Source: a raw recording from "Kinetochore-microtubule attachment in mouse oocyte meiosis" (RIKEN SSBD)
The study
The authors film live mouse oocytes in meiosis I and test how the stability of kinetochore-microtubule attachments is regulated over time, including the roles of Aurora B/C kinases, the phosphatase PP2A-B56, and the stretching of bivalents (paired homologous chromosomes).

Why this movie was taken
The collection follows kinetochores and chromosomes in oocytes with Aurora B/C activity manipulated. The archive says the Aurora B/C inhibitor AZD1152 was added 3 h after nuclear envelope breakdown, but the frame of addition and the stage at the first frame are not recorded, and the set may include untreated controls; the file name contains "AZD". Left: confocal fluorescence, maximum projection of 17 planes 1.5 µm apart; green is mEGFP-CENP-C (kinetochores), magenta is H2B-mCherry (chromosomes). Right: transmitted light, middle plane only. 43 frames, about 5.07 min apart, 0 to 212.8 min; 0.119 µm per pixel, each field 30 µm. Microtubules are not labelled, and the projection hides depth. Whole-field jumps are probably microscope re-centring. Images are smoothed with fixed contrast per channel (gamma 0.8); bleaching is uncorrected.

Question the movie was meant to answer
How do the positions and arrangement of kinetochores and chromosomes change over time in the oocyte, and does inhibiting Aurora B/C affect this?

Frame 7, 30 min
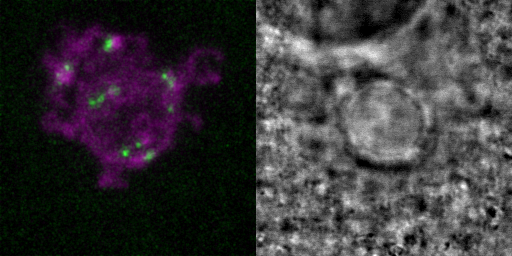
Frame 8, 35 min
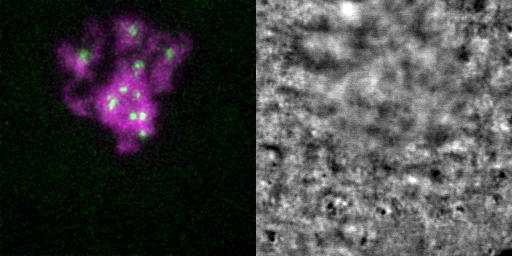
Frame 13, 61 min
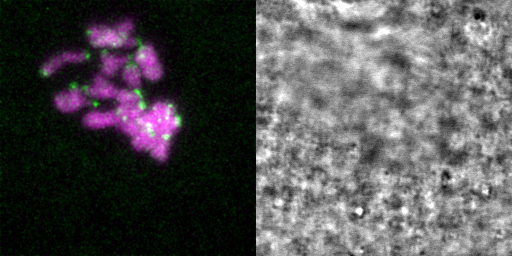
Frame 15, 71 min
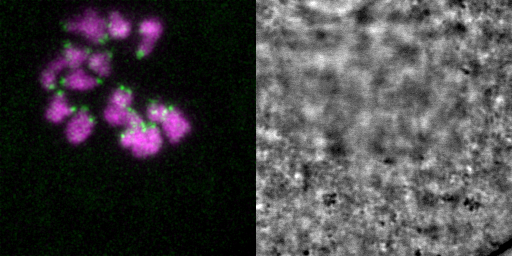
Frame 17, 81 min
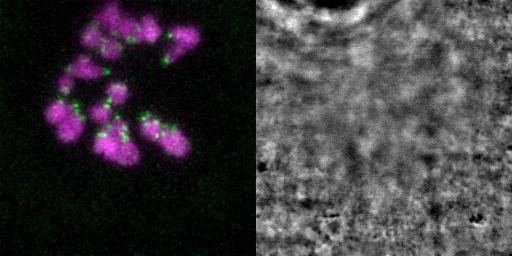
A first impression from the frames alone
CENP-C transiently coats whole chromosomes after presumed nuclear envelope breakdown. CENP-C is almost absent from non-centromeric chromatin up to 30 min. It rises over the lobes from 35 min, makes them visibly paler at 41-46 min, and has started to fall by 61 min. H2B and the kinetochore foci stay bright, so neither bleaching nor chromatin crowding alone explains the rise and fall. Inference: cytoplasmic tagged protein gains access at breakdown and binds chromatin loosely before it is removed, outcompeted or regulated by kinases. Excess tagged protein may exaggerate this.

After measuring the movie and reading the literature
CENP-C briefly coats whole chromosomes in mouse oocytes
In two of two live mouse oocytes filmed at this stage, a tagged centromere protein spread over whole chromosomes just after the nucleus opened and then faded, and in both oocytes filmed later it spread over them again around the end of the first division, so simple access at nuclear opening cannot be the whole cause.

Seen. CENP-C marks centromeres, and for most of meiosis I these oocytes show dots on nearly clean chromosomes. Shortly after the nucleus opens, in 2 of 2 oocytes filmed then, green covers the chromosomes. In the main movie the arm ratio dips to 0.03 at 30 min, reaches 0.46 at 46 min and falls to 0.04; in L12 it goes from 0.02 to 0.31 to 0.01. Threads and lobes without foci are outlined. Pixels of equal H2B brightness rise and fall too, and three focus masks agree, so compaction, bleed-through, bleaching and masking do not produce it. Projection and smoothing can inflate crowded regions but not isolated threads.

The order helps. Nucleoplasmic green drops while the nucleolus is still visible, the nucleolus disperses, then the coat builds. This fits protein mixing as the nucleus opens, the first reader's idea.

Access is not enough. In L4, which extrudes a polar body, arms are clean in metaphase I, reach about 0.17 in anaphase with chromosomes still apart and about 0.49 in telophase, and fall to 0.10-0.11 on entering meiosis II. Total green over H2B rises from 0.289 to 0.796, so packed foci alone are not the cause. L18 also coats strongly around anaphase: 2 of 2. No nucleus opened at this time.

Inferred. CENP-C's affinity for ordinary chromatin probably changes with cell-cycle state, perhaps by phosphorylation; about 65%. No kinase was measured. One fact argues against the simplest version: the first coat forms after the nucleus has opened, when Cdk1 is already active, so low Cdk1 alone does not explain it.

L18 is a lead only. Its arms recoat from the first metaphase frames (0.11 to 0.47 before anaphase), its cleavage bulge regresses, and its chromosomes remain coated to the end. Aurora B/C inhibition could give all three; so could an unhealthy oocyte. The record does not say which oocyte received drug, and it is one cell. I put Aurora B/C as the remover at about 25%.

The protein is tagged and probably expressed from injected mRNA, so dose may exaggerate weak binding. Dose does not easily explain arms clearing in L4 while its cytoplasm brightens.

The source paper (Yoshida et al. 2015) could not be opened. The nearest paper opened describes overexpressed CENP-A drawing CENP-C onto chromatin in fly oocytes. What is left as new is the timed coat, its loss, and its return around anaphase I, in four oocytes altogether.

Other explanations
1. Access only: cytoplasmic protein reaches chromatin at opening and is later outcompeted (first reader). For: nucleoplasmic dip, then coat, 2 of 2. Against: the coat returns in 2 of 2 later oocytes without a nucleus opening. About 15% as sole cause; likely as the supply step.
2. Overexpression: excess protein fills weak sites. For: this laboratory injects mRNA (related paper); dose and endogenous protein untested. Against as the timing cause: in L4 cytoplasmic green rises (halo 7.9 to about 11) while arms fall (0.077 to 0.02). About 60% that it exaggerates the coat, 10% that it sets the timing.
3. General stickiness of an mEGFP fusion, or a change in chromatin that any protein would show. Against: H2B-bright metaphase arms are clean. No unrelated fusion in the set. About 15%.
4. Release from the nucleolus: timing fits L2 and L12, but no green store is seen and the later coat has none. Under 5%.
5. Imaging artefact. Maximum projection raises overlapping signal and hides depth; smoothing and foci haze inflate packed chromatin, so telophase heights are upper estimates. It cannot give the matched-H2B rise and fall or the coated isolated threads. Under 3% for the first coat, about 5% for the second.
6. L18's early recoating is oocyte variation, damage, or gradual approach to anaphase rather than drug. About 50%.

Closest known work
PMC10721191 (opened in passages), the nearest opened: in Drosophila oocytes overexpressed CID (CENP-A) spreads over meiotic chromatin and recruits CENP-C there, while transgenic CENP-C goes to centromeres in metaphase I. Same: CENP-C on non-centromeric oocyte chromatin. New here: without added CENP-A as far as known, in mouse, timed, lost and regained.
PMC7438335 (search abstract only): BAF leaves chromatin when phosphorylated at mitotic entry and rebinds after PP2A dephosphorylation. Same kind of switch; different protein, no coat after opening mentioned.
PMC7253481 (passages): same laboratory, tdTomato-CENP-C as a kinetochore marker in mouse oocytes; no arm coat in the passages read.
PMC7363986 (passages): describes the source paper's inhibitor experiment; nothing on CENP-C arms.
PMC5241120 (search abstract only): CENP-C and CENP-T recruit outer kinetochore complexes; not arm binding.

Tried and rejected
Bleed-through, bleaching, compaction, mask choice and packing of foci as causes. Total green as a conserved amount: rejected, because maximum projections do not conserve intensity; used only as a ratio to H2B. Comparing ratios across movies: rejected, contrast is set per movie. Spot height in L18: unreliable once chromosomes pack. 15 of 42 L12 frames are black, so its peak and decay are approximate. 'Low Cdk1' as a complete switch: weakened by the first coat following nuclear opening. All ten literature searches were used; none returned a report of CENP-C coating arms. Not runnable here: single planes, treatment assignment, control fusion, endogenous staining.

